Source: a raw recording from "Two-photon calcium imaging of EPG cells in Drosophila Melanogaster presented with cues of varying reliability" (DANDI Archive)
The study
The authors image EPG neurons, the head-direction (compass) cells of the Drosophila central complex, in head-fixed flies walking on an air-supported ball. A bright stripe and/or wind gives direction. They ask how cue reliability shapes the head-direction signal and how cues are combined and learned.

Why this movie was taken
One of many recordings across cue conditions. Here the stripe is the only cue, in closed loop (it moves with the fly's turns), before a stripe-and-wind block. Adult female, 60D05/GCaMP7f; GCaMP7f brightens with calcium, a proxy for activity. The protocerebral bridge runs across the frame; each half maps the full circle of directions. Top: fluorescence, mean of 12 planes, so depth is lost. Bottom: rise above each pixel's 20th percentile in the clip; leftover brain movement also shows, and steady signal is removed. 183 frames, 0 to 59.48 s, about 0.33 s apart, each averaging 3 volumes; motion-corrected in plane, smoothed, fixed contrast. Scale not recorded; view rotated, possibly mirrored. Stripe and fly are not shown. Recorded heading (cumulative degrees): 0 at 0 s, -217 at 13.5 s, -255 at 19.5 s, -483 at 30 s, -580 from 40.5 to 43.5 s, -777 at 57 s, -765 at 58.5 s. The clip had the most turning of three random stretches.

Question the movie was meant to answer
How, if at all, does EPG activity across the bridge relate to the fly's heading when a stripe is the only cue?

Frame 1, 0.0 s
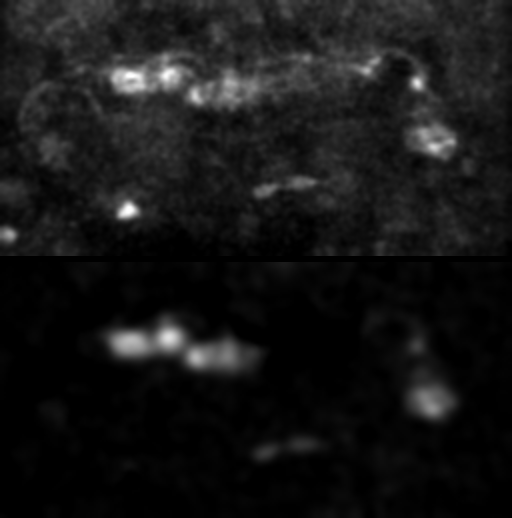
EPG neurons form the fly's compass. Each has its dendrites in one wedge of the ring-shaped ellipsoid body and sends an axon to a glomerulus of the protocerebral bridge. In other work, local excitation and broad inhibition confine activity to one bump on the ring. Turning signals shift the bump, and visual input through ring neurons anchors it to landmarks. Because each half of the bridge carries the full circle, one ring bump should appear as two, one per half, shifting together along the bridge. The offset between bump and heading differs among flies, so the test here is whether the bumps follow a turning fly with only a stripe to steer by.

At this moment, EPG calcium is concentrated in a run of neighbouring glomeruli extending from one half's middle toward the midline, and in a second patch at the far end of the other half. The glomeruli between them are near baseline, as expected for paired bumps, though the first is broad and uneven. The weaker paired signal below the bridge is probably other EPG processes, perhaps in the ellipsoid body. The brightest compact spot below the bridge nearly vanishes from the rise map, so it is steady signal. One frame cannot show heading tracking; this is the reference at heading 0.

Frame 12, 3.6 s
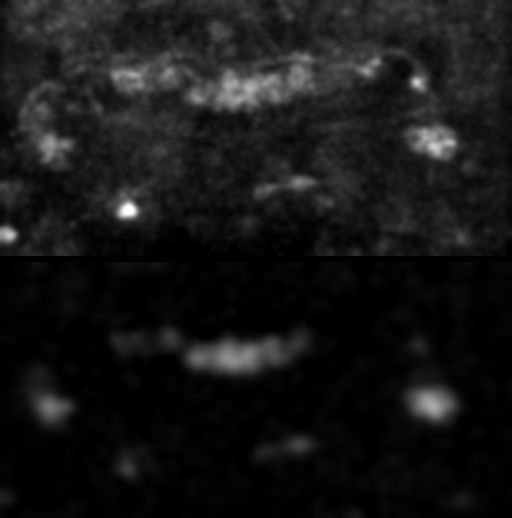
The EPG bump has shifted along the bridge by about one glomerulus, mostly between 2.9 and 3.6 s. Until then it only crept forward, by less than half a glomerulus. Then calcium fell in the middle glomeruli of the first half, while it stayed high beside the midline and spread across it into the inner glomeruli of the other half. The outer end of the first half, nearly silent at the start, switched on, and the opposite outer end stayed active.

Four active regions need not mean extra bumps. Each half carries the full circle, so its inner and outer ends represent neighbouring directions; a single ring bump crossing that seam should light both ends of both halves. Turning input probably moved it by exciting EPGs on one flank while inhibition quieted the other. Recorded heading fell steadily to -56 degrees by 3.0 s, when the bump had moved only about 20; it then caught up within a second. Direction and size fit heading tracking with some lag, though one short turn cannot establish it.

The compact spot below the bridge now shows a faint rise, so it is not entirely steady, though brain movement could explain this.

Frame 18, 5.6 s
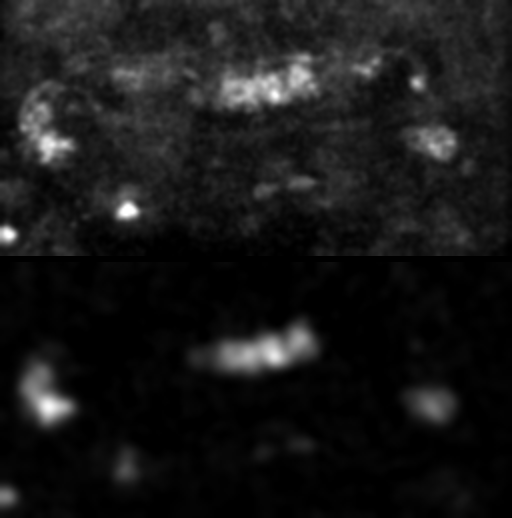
The EPG bump keeps moving in the same direction along the bridge, in two steps: nearly half a glomerulus by 4.2 s, a hold until 4.9 s, then a further half glomerulus by 5.6 s. In the first half, the middle glomeruli fall to baseline and those nearer the midline dim, while the outer end brightens and activity spreads to its inward neighbour. In the other half, the inner glomeruli brighten and the outer end fades.

This supports one ring bump crossing the seam: activity leaving one end of each half re-enters at the other, and both copies move together. Probably turning input excites the leading flank while inhibition silences the trailing one. The active glomeruli also brighten, which could mean a stronger drive while turning, though calcium accumulation is another possibility.

The weak paired signal below the bridge fades, so those processes probably belong to EPGs the bump is leaving. Recorded heading was -70 degrees at 4.5 s, when the bump stood about 75 degrees round the ring from its start, so the two agree well so far.

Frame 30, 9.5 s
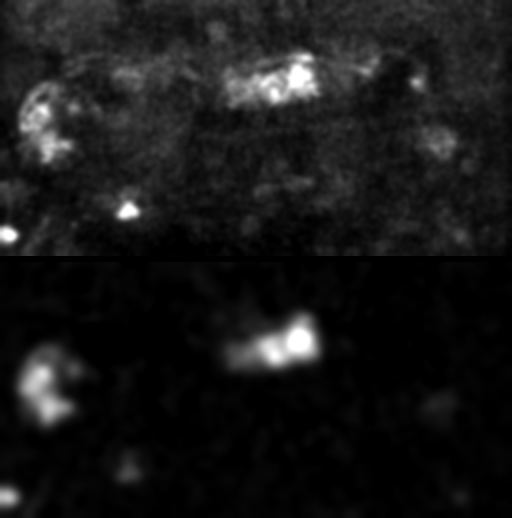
The EPG bump has nearly finished crossing the seam, still moving the same way along the bridge. It held almost still until about 6.9 s, then shifted gradually, by less than one glomerulus. In the other half, calcium climbs strongly in the inner glomeruli and fades almost to baseline at the outer end. In the first half, the glomeruli beside the midline dim, while activity at the outer end shifts inward and a faint signal appears in the next glomerulus along.

Four active regions are thus reducing toward two, one per half, which strengthens the single-bump reading: the extra patches were the trailing flank. Probably the leading EPGs gain recurrent excitation while shared inhibition silences those left behind, making the bump narrower and its peak stronger. Calcium building up while the bump moves slowly could also raise that peak.

The pause was not a pause in turning, at least at the 1.5 s sampling of heading, which fell smoothly from -101 degrees at 6.0 s to -143 at 9.0 s. The bump therefore follows the turn in direction but now trails it by nearly half a glomerulus.

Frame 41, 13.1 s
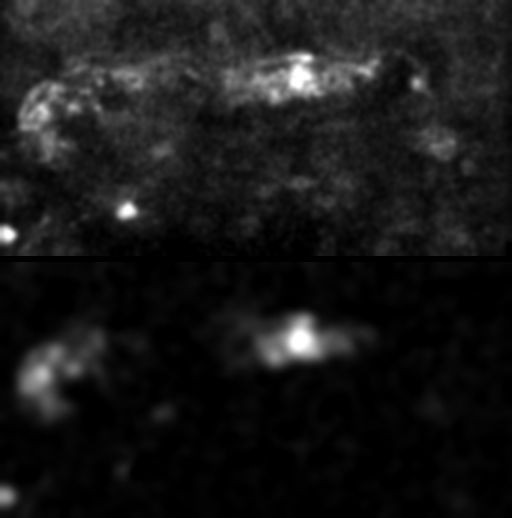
The EPG bump keeps advancing the same way, but slowly, by about one glomerulus in 3.6 s. In the first half, calcium falls at the outermost glomeruli while the next ones inward become active, most clearly after 12 s. In the other half, the brightest inner glomerulus stays bright, while its flanks trade: the side toward the midline dims and the side away from it fills in. The far outer end drops to near baseline. Both copies thus move together, probably because turning input recruits EPGs on the leading flank as inhibition quiets the trailing one.

The narrowing noted at 9.5 s did not last: both patches are now more spread out and the first half's is dimmer.

The bump has travelled roughly half a circle, about 175 degrees, since the start. Recorded heading had already reached -195 degrees at 12.0 s, when the bump stood near 163, so it follows the turn but lags by about three quarters of a glomerulus. Heading tracking is now well supported in direction and approximate size, but nothing here separates stripe input from self-motion signals.

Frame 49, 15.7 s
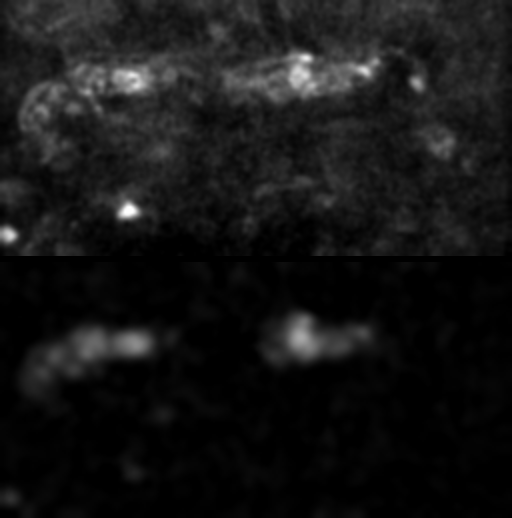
The EPG bump wavers and then jumps forward. It moved ahead by almost half a glomerulus by 13.7 s, slipped back by 14.4 s, and then advanced most between 15.4 and 15.7 s. In the first half, the outermost glomeruli lose calcium while those nearer the half's middle switch on, so the strongest activity is now well inward. In the other half, the brightest inner glomerulus dims sharply and its midline flank fades, leaving relatively more activity on the outward side.

The two copies move in the same direction, but unequally: the second peak weakens more than it shifts. Slow decay of GCaMP7f in the glomeruli being left could explain this, as could uneven sampling of glomeruli.

The jump of about 30 degrees is hard to credit to turning alone, because recorded heading barely changed, from -217 degrees at 13.5 s to -220 at 15.0 s. The bump had fallen about 30 to 40 degrees behind, so it may be catching up, perhaps pulled by the stripe's position. A quick turn between heading samples is the alternative.

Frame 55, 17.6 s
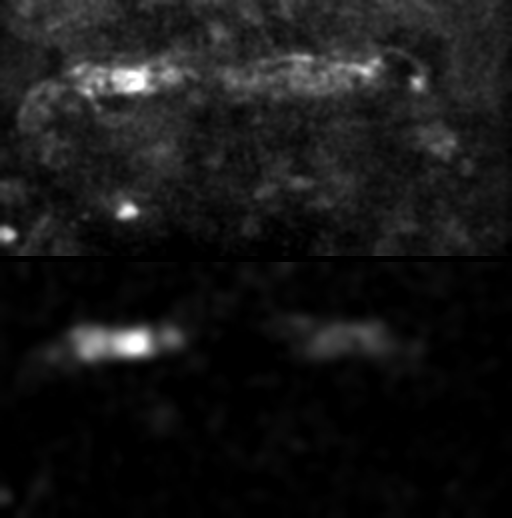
The EPG bump advances further in the same direction, but not smoothly. Both copies jump forward by 16.0 s, slip partly back at 16.7 s, then advance again until 17.6 s. In the first half, calcium clears from the outermost glomeruli, concentrates in a middle glomerulus and spreads to the next one toward the midline. In the other half, the inner peak is lost and weaker activity spreads outward. Both copies slip together while the surrounding tissue stays steady, so the bump itself probably wavered, perhaps with small counter-turns too brief for the heading samples.

The second copy stays dim, whereas it was the stronger one at 9.5 s. Its inner peak collapsed within about two thirds of a second and stays low, so slow GCaMP7f decay, suggested at 15.7 s, explains the imbalance poorly; fixed differences among glomeruli seem likelier.

The direction still fits falling heading, but the size does not: the bump advanced about 40 degrees while recorded heading changed by little more than 10, from -220 degrees at 15.0 s to -228 at 16.5 s and only slightly further since. The bump has gone from lagging to leading by about half a glomerulus, so tracking is approximate.

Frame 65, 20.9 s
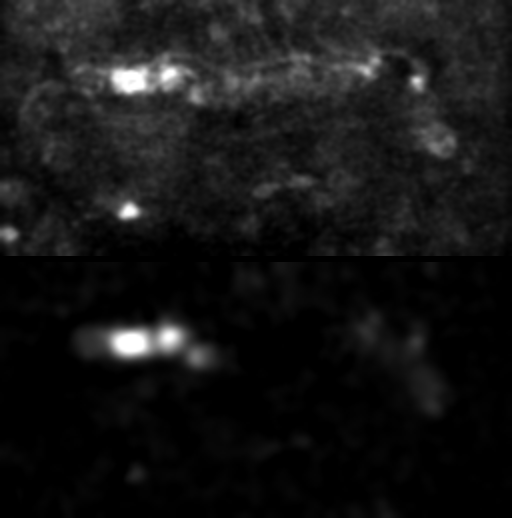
The EPG bump pauses until about 18.6 s, then moves on steadily in the same direction. In the first half, the trailing outer glomeruli lose calcium, the middle one brightens, and its neighbour toward the midline climbs strongly. From 19.9 s a third glomerulus nearer the midline joins. In the other half, the faint middle patch fades and weak signal reaches the outer end, so both copies shift together, though the second remains very dim. Probably turning input is recruiting the leading EPGs while inhibition quiets the trailing flank.

The pattern now approaches that at 0 s: the first half active from its middle toward the midline, the other near its outer end. The bump has nearly completed a lap of the ring, about 320 degrees. Recorded heading went from -241 degrees at 18.0 s and -255 at 19.5 s to nearly -300 now, so the bump leads by about half a glomerulus. Its quickening matches a faster turn, which rose from about 10 to 30 degrees per second.

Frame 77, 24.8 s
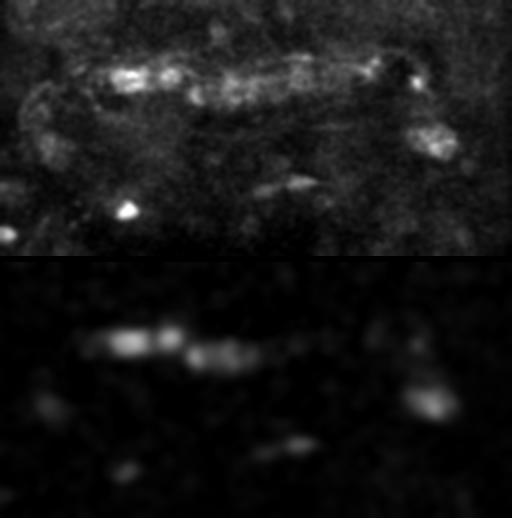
The EPG bump comes roughly full circle and then stalls near its starting position. In the first half, the middle glomeruli stay strongly active until about 22.9 s and then dim steadily, while calcium spreads through the glomeruli nearer the midline. In the other half, the outer end brightens mostly by 22.9 s and then holds. By 24.8 s the first half's outer end shows a faint signal, as in the first seam crossing, so the bump is probably approaching the seam again. The leading EPGs gain activity before the trailing ones are silenced, leaving the bump broad and its peak lower.

The paired signal below the bridge also returns, having faded as the bump left this sector. That recurrence strengthens the view that it comes from EPG processes tied to these headings.

Heading kept falling through the stall, from -328 degrees at 22.5 s to -367 at 24.0 s. The bump's mean position hardly changed between about 23.2 and 24.8 s, apart from a small slip back, so its lead of half a glomerulus has become a lag of similar size. A lag also built up here at the start of the clip, which suggests that the bump crosses this sector unevenly.

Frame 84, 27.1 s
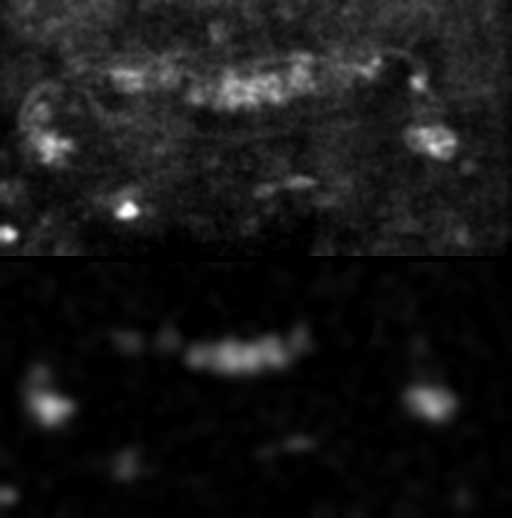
The EPG bump is crossing the seam a second time, still moving in the same direction. It barely shifts until about 25.5 s, then moves mostly from there to 27.1 s, with a brief slip back near 26.5 s. In the first half, the middle glomeruli lose most of their calcium while those beside the midline brighten, and activity spreads into the other half's inner glomeruli. The first half's outer end switches on strongly, and the opposite outer end stays active. The paired signal below the bridge weakens, as it did on the first crossing, which again ties it to the sector being left.

This repeats the sequence seen by 3.6 s, so the same glomeruli are recruited in the same order on a second lap. Recurrent excitation and inhibition probably hand activity across the ring without a gap. Recorded headings are -407 degrees at 25.5 s and -441 at 27.0 s, or -81 after removing one turn. The similar pattern on the first lap came near -65, so the bump-to-heading offset is similar to within about half a glomerulus. Stripe and self-motion inputs remain inseparable.

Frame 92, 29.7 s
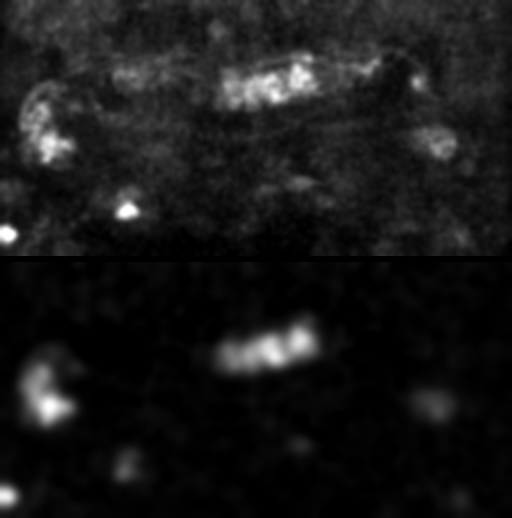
The EPG bump moves off the seam in the same direction, mostly between 28.1 and 28.8 s, with a smaller step by 29.7 s. The trailing flank clears: glomeruli between the first half's middle and the midline fall to baseline, and the second half's outer end fades to a weak signal. The leading flank strengthens: calcium rises in the second half's inner glomeruli, most in those farther from the midline, and spreads inward from the first half's outer end. The bump has become more compact with a higher peak, as on the first crossing, probably because recurrent excitation builds at the new position while shared inhibition silences the EPGs left behind.

Recorded heading was -461 degrees at 28.5 s and is now close to -480, or about -120 after removing one turn. On the first lap heading was -124 at 7.5 s, and the active glomeruli then were nearly the same as now. The bump-to-heading offset is therefore closely similar on both laps at this heading.

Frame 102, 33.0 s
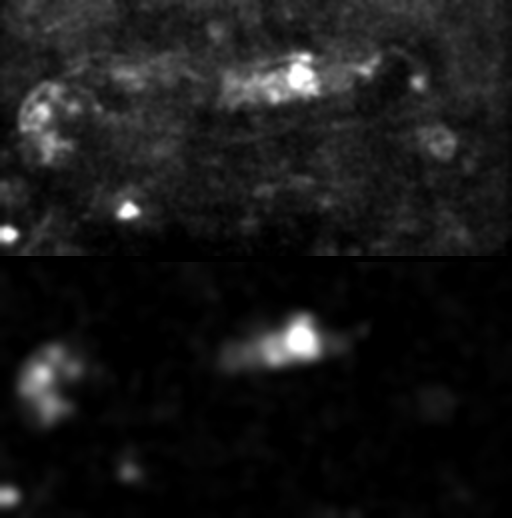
The EPG bump advances slowly in the same direction, now almost clear of the seam. It holds nearly still until 30.7 s, then by 31.4 s calcium rises sharply in the second half's leading inner glomerulus, while its neighbours toward the midline dim gradually. By 33.0 s a faint signal appears in the next glomerulus outward, and that half's outer end is near baseline. In the first half, activity drains from the outermost glomerulus and spreads inward.

The second half's peak strengthens but its counterpart in the first half does not. That inner glomerulus also became very bright on the first lap, so fixed differences among glomeruli probably add to any recurrent excitation.

The advance of about 35 degrees fits recorded heading, which went from -483 degrees at 30.0 s to -500 at 31.5 s and -524 at 33.0 s. After removing one turn heading is -164. The closest pattern on the first lap came near 10.8 s, just after a recorded -173, so the offset is again similar to within a fraction of a glomerulus.

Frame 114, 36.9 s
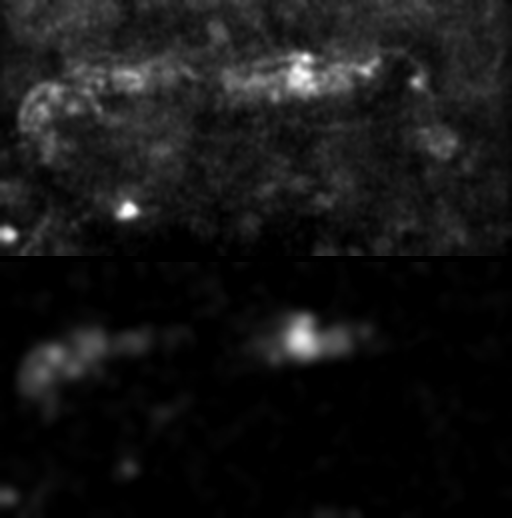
The EPG bump holds its position for about three seconds, apart from a small advance and slip near 33.7 s, then steps forward by over half a glomerulus between 36.3 and 36.9 s. During the hold the two peaks barely move, while the trailing glomeruli nearest the midline in the second half slowly lose calcium. At the step, activity in the first half drains from the outer end and spreads inward towards the middle. In the second half the bright inner glomerulus dims, its midline-side neighbour falls sharply and its outward neighbour brightens.

Both copies become dimmer and the first more spread out, as at 13.1 s on the first lap. Brain movement in depth would not easily shift both halves consistently.

Recorded heading kept falling slowly during the hold, from -524 degrees at 33.0 s to -551 at 36.0 s. The bump fell about 25 degrees behind and the step largely closed that gap, so no burst of turning is needed to explain it; a delayed correction, perhaps from the stripe, is possible. A closely similar pattern came at 13.4 s, near heading -217, against about -195 now after removing one turn. The offset therefore differs between laps here by about half a glomerulus.

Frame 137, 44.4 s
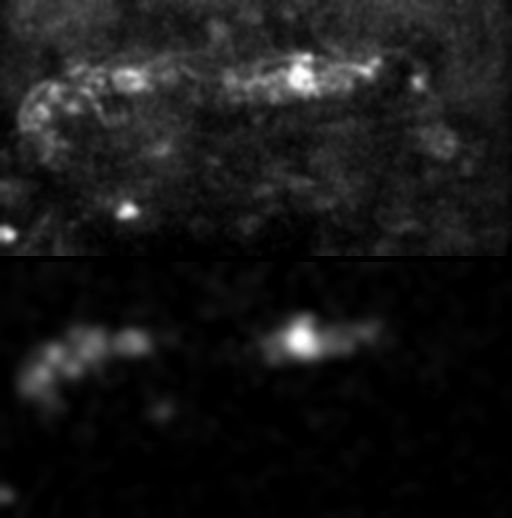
The EPG bump wanders back and forth without net progress until about 43 s. In the first half, the middle glomerulus recruited at 36.9 s loses its calcium by 39.5 to 40.5 s, leaving activity toward the outer end. In the second half, the bright inner glomerulus peaks near 40.5 s and its midline-side neighbour partly refills. Both copies retreat together by about half a glomerulus, so the step reported at 36.9 s was largely temporary. They jump forward again at 40.9 s, slip slowly back, and from 43.5 s advance slightly; by 44.4 s the first half's middle glomerulus is clearly active again.

Heading does not mirror this wandering. It fell from -560 degrees at 37.5 s to -580 at 40.5 s while the bump slipped back, then stayed at -580 until 43.5 s while the bump swung over about half a glomerulus. Recurrent excitation and a steady stripe could both hold the bump near one place, but not exactly. A diffuse haze above the bridge between 42 and 43.5 s suggests some brain movement, but the larger swings occur outside it.

After removing one turn, heading is -220, as recorded at 15.0 s, and the bump's average position matches that of 13 to 15 s closely. This strengthens the case for a stable offset.

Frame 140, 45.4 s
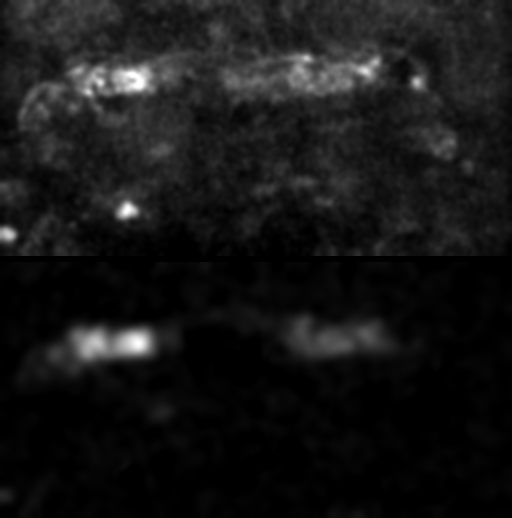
The EPG bump leaves its hold and moves nearly one glomerulus further in the same direction, mostly after 44.8 s. In the first half, calcium drains from the outer end while two glomeruli near the middle brighten strongly, with only a trace in the next one toward the midline. In the other half, the bright inner glomerulus collapses, its midline-side flank clears, and weaker activity spreads outward. Turning input has probably recruited the leading EPGs as inhibition silenced the trailing ones. The surrounding tissue barely changes, arguing against brain movement.

The first copy strengthens as the second weakens, as it did from 15.7 to 17.6 s. That repeat favours fixed differences among glomeruli over a change in the bump's total drive.

Recorded heading fell from -580 degrees at 43.5 s to only -594 at 45.0 s, so the bump moved about 40 degrees while the fly turned little more than 10. After removing one turn, heading is about -234, and the pattern is almost identical to that at 16.3 s, close to the recorded -228. On both laps, then, the bump jumps ahead of a small turn at nearly the same heading.

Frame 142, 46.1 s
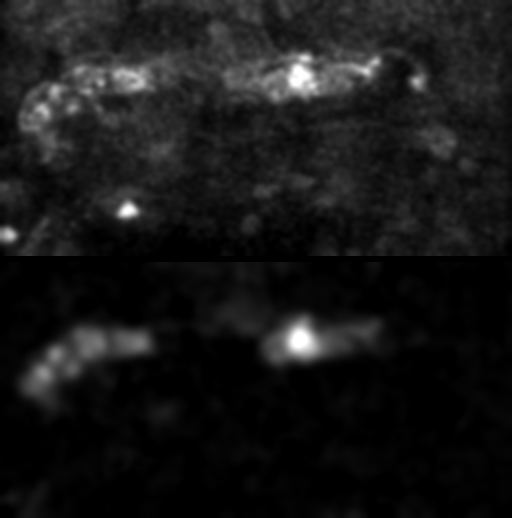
The EPG bump slips back by nearly one glomerulus, undoing the advance reported at 45.4 s. It barely changes until 45.8 s, then both copies retreat within about a third of a second. In the first half, the two middle glomeruli lose much of their calcium while the outer end switches on. In the other half, the bright inner glomerulus returns sharply with its midline-side neighbour, and activity farther out fades.

A brief counter-turn could have excited EPGs on the former trailing flank while inhibition quieted the others. A correction by the stripe is also possible. The last recorded heading, -594 degrees at 45.0 s, comes before the slip, so this interval alone cannot test either. The bright spot below the bridge holds, although a faint haze appears above the bridge, so some movement in depth remains possible.

The pattern again resembles that of the recent hold. The second copy regains strength in this sector, again favouring fixed differences among glomeruli.

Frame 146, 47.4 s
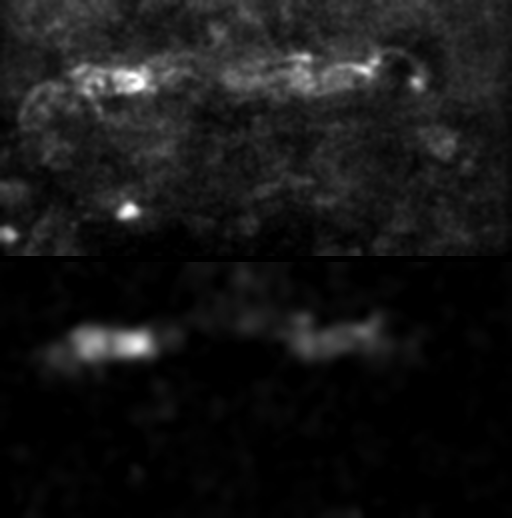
The EPG bump reverses again and regains the position it reached at 45.4 s. The retreat deepens slightly until 46.4 s. By 46.7 s both copies have turned forward, and they continue to 47.4 s. In the first half, the outer glomeruli lose almost all their calcium while the two near the middle brighten, with a trace in the next one toward the midline. In the other half, the bright inner glomerulus collapses and weaker activity remains from there outward. The slip at 46.1 s was thus a brief excursion of little more than a second.

Recorded heading did reverse, from -594 degrees at 45.0 s to -588 at 46.5 s. The counter-turn is in the right direction, but the bump swung by about 50 degrees, far more than 6. Either the fly turned further between the samples or the bump overreacts here. Similar wavering occurred near 13.7 and 16.7 s and from 36.9 s, mostly in this sector, where the fly was also turning slowly. It may make small corrections near this heading, or the bump may be locally unstable; the sampled heading does not separate the two.

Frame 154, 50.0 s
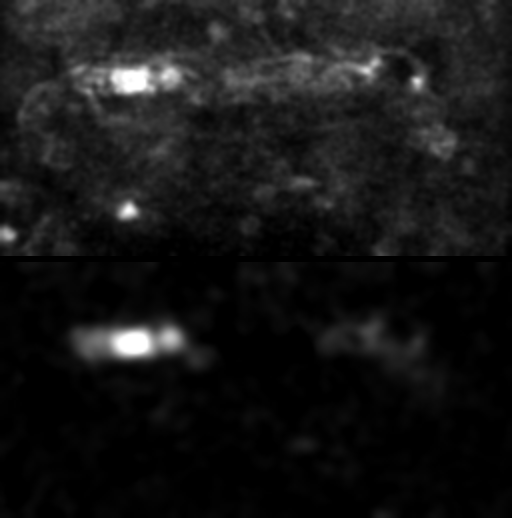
The EPG bump leaves the sector where it had wavered and advances by about one glomerulus in the same direction. Until about 49.0 s it mostly builds in place: in the first half, calcium rises in the leading middle glomerulus. By 49.7 s the next glomerulus toward the midline switches on, with a trace beyond it by 50.0 s, while the trailing outer one dims. In the other half, the inner side clears and weak activity spreads toward the outer end. Renewed turning input probably recruits the leading EPGs as inhibition quiets those behind. The second copy stays dim while the first grows, as on the first lap, again suggesting fixed differences between glomeruli.

A faint trace of the signal below the bridge also reappears, as it did in this sector on the first lap.

Recorded heading supports the renewed turn, falling from -601 degrees at 48.0 s to -624 at 49.5 s, and is now about -630, or -270 after removing one turn. The pattern is almost the same as at 19.9 to 20.3 s, when heading was also near -270. The offset is closely repeated, with the bump leading by about half a glomerulus on both laps.

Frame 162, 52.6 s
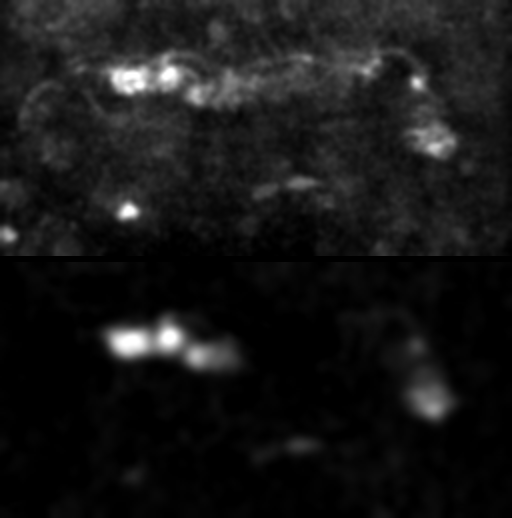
The EPG bump advances smoothly by about one glomerulus in the same direction, with no reversal this time, and nears the end of a second lap. In the first half, the trailing outer glomerulus falls silent by about 51.3 s as its neighbour on the leading side reaches full strength. Two more glomeruli toward the midline then fill in gradually. In the other half, the weak middle signal fades while the outer end strengthens, mostly after 51.6 s. Probably sustained turning input recruits the leading EPGs, while recurrent excitation keeps the middle ones active, so the bump broadens. The first half's outer end is still silent, so the seam crossing has not begun.

The paired signal below the bridge brightens again, as it did in this sector on the previous lap.

Recorded heading fell quickly and steadily, from -624 degrees at 49.5 s to -654 at 51.0 s and -689 at 52.5 s, about 22 degrees per second, and the bump kept pace. After removing one turn heading is -329, and the pattern matches that at 22.9 s, just after a recorded -328. The offset is again nearly the same on both laps.

